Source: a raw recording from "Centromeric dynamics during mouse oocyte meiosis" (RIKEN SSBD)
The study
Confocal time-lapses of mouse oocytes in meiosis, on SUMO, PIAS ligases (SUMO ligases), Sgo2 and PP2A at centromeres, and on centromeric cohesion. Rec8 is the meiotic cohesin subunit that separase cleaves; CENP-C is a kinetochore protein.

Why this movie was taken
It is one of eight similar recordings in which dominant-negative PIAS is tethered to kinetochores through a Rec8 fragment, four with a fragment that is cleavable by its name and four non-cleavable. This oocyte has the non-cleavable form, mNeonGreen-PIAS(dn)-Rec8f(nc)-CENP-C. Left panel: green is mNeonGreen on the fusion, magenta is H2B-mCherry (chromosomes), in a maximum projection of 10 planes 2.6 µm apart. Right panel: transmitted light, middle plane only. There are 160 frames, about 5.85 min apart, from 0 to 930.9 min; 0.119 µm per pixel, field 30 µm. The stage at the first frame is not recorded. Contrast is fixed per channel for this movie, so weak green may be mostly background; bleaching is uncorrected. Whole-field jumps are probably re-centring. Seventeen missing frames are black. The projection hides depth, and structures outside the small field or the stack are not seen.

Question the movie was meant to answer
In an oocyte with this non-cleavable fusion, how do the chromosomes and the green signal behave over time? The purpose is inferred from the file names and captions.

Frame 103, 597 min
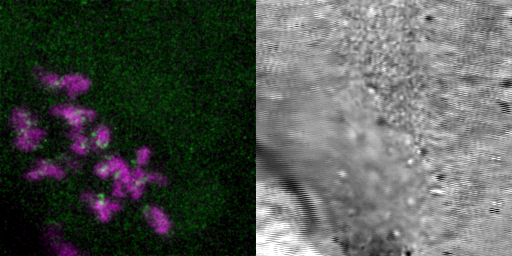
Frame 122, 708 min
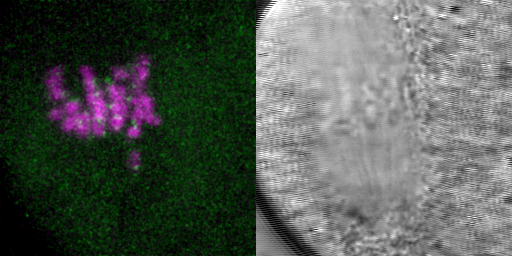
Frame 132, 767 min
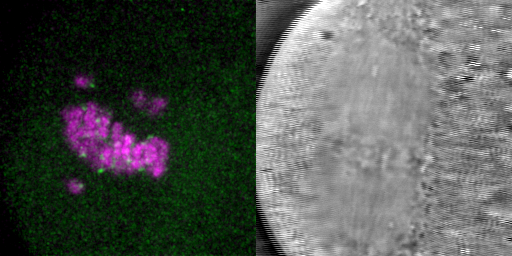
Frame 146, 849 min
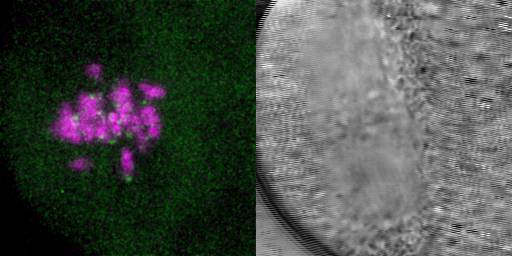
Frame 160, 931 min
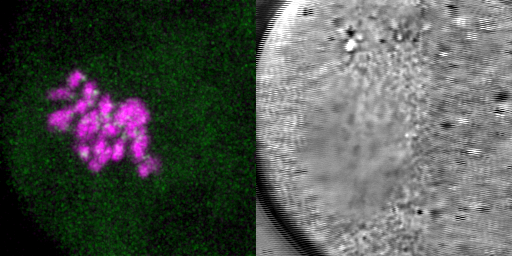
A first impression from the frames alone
Narrow bodies with one poleward fusion focus and a trailing arm look like single chromatids. Seen: small, narrow bodies lie well off the plate at 820 and 849 min. The clearest, over 3 µm long, has its fusion focus at the poleward tip and its arm toward the plate. Known: mouse chromosomes are telocentric, and sister centromeres normally stay paired until anaphase II. Inference: some pairs may have lost centromeric cohesion during the arrest, as expected if kinetochore-tethered PIAS(dn) weakens protection by Sgo2-PP2A. A pair attached to one pole, or sister foci merged by resolution, remains possible. According to my notes, stray bodies also occur with the cleavable fusion, so the construct difference does not explain them.

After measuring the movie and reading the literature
Probable single chromatids wander in meiosis II oocyte
In this mouse oocyte, small chromosome bodies with about half the expected DNA signal, usually showing at most one centromere spot, repeatedly sit off the meiosis II plate on both sides, as expected if some sister chromatids came apart too early, although intact pairs cannot be excluded for the particular bodies named.

The tests that would settle this cannot be run: there are no spreads, no independent centromere or cohesin stain and no oocyte without PIAS(dn). One of two usable cleavable oocytes also shows the same bodies. The claim is therefore limited to what these bodies look like in five oocytes.

At meiosis II each chromosome should be a pair of joined sister chromatids held at the plate. In the main oocyte, small bodies stand more than 2 µm off the plate line in 34 of 42 usable frames, on both faces at once in 13. Their median share of projected H2B is about 2.6%, near the 2.5% expected for a chromatid. Size alone does not prove it: 6 of 22 loose bodies in prometaphase II of L31, whose plate later looks orderly, are just as small.

The better test is the number of centromere spots. Across three non-cleavable oocytes, 16 of 147 small MII bodies had two or more foci, against 20 of 33 pair-size bodies in prometaphase II. The detector can therefore see double foci. Yet 55 small bodies had none, bodies recur between frames, and projection can merge or hide foci.

The named lower bodies are elongated with their strongest focus at the poleward tip, well above background. They hold 2.9-4.6% of H2B, and some frames show three peaks, so a pair drawn to one pole is about as likely. The upper body of frame 141 has only a weak tip signal.

I judge single chromatids about 70% likely for most small bodies. Small bodies already appear in early prometaphase II, but many are dim and L31 has some too, so when cohesion was lost remains open. The cause is untested, and nothing here bears on Sgo2-PP2A.

Non-cleavable oocytes repeat it in 3 of 3 (34/42, 24/54 and 25/58 frames). Cleavable L31 has none (0/49), but L51 has them in 49/56 after an unusually large telophase mass and a lagging point. L42 left the field. Green fades in both forms, so release of the cleavable tether is not shown.

The nearest paper I opened, PMC12618256, shows single chromatids scattering in live MII eggs after REC8 degradation. The probable source, Ding et al. 2018, I could not read; its title, a later citation about PIAS and the Fig4A-C file names suggest that this movie belongs to its test of cohesion maintenance. Little is left as new, so interest is low.

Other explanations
1. Intact pairs drawn to one pole, or end-on: about 20% for most bodies, about 50% for the named lower body. For: 2.9-4.6% H2B and up to 3 peaks; foci can merge; small bodies in L31 prometaphase II. Against: 16/147 versus 20/33 double-focus rate.
2. Spindle or congression defect, or aneuploidy, without cohesion loss: not excluded; it may coexist. For: L51. But L51 telophase chromatin is 61-65 µm² against about 38-44 in main, with a lagging point: an abnormal MI, so a poor control either way.
3. Toxicity of the fusion or imaging damage: not testable without a PIAS-free or uninjected oocyte.
4. Incomplete release of the cleavable fusion: not tested. Late MII/MI focus contrast: main 0.30/0.48, L24 0.27/0.48, L2 0.25/0.43, L31 0.17/0.36, L51 0.25/0.49; bleaching uncorrected, so green does not show cleavage.
5. Noise, jumps or polar-body material: noise excluded for the lower tip foci; re-centring cannot detach a body within one frame; the named bodies lie on the MII spindle inside the oocyte.

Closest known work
Nearest opened paper: PMC12618256 (passages). Same: live MII mouse eggs with single chromatids separating and scattering, up to four per egg within 1.5 h. Differs: REC8 degradation in place of tethered PIAS(dn). Left as new: nothing beyond a live example under this construct, probably in the source itself.
- PMC12436617 (passages): single sister chromatids in spreads after the MI-MII transition with unrestrained separase; cites Ding 2018 for PIAS. Same phenotype, different cause.
- Ding et al. 2018 (not opened, no PMC text found): probable source; same perturbation inferred.
- PMC5454377 (abstract only): age-related premature sister separation in MII through low securin.
- PMC8013787 (passages): arrested MII oocytes show 20 dyads in spreads.
- PMC8629431 (searched for SUMO, no match): background on centromeric REC8 cleavage.

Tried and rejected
- My first size reference (L31 loose pairs all 4-5 µm²) was too selective: they range widely and 6 of 22 are 3 µm² or less.
- Dating cohesion loss to frames 102-106: withdrawn as shown, kept as possible.
- Noise as source of the lower tip foci: rejected.
- Threshold artefact: all three non-cleavable oocytes stay positive at three thresholds; L31 is 0/49, 0/49, then 9/49 at the tightest, where plates may fragment. Medians from that gate are circular and not used.
- Loose gate in L24: early counts up to 8 include a plate seen face-on.
- Green loss as readout of cleavage: not discriminating.
- L42: leaves the field. L10 and cleavable L19 not opened (limit of five).
- No single body was tracked through time; the frame interval is too long.

Projection: 10 planes 2.6 µm apart can make an end-on pair look small, merge sister foci, dim a defocused body, hide plate chromatin (raising stray shares) and overlay two bodies. Smoothing and gamma add error; gamma was inverted for the H2B shares. Projection cannot create gaps between a body and the plate, and no averaging over time was used.

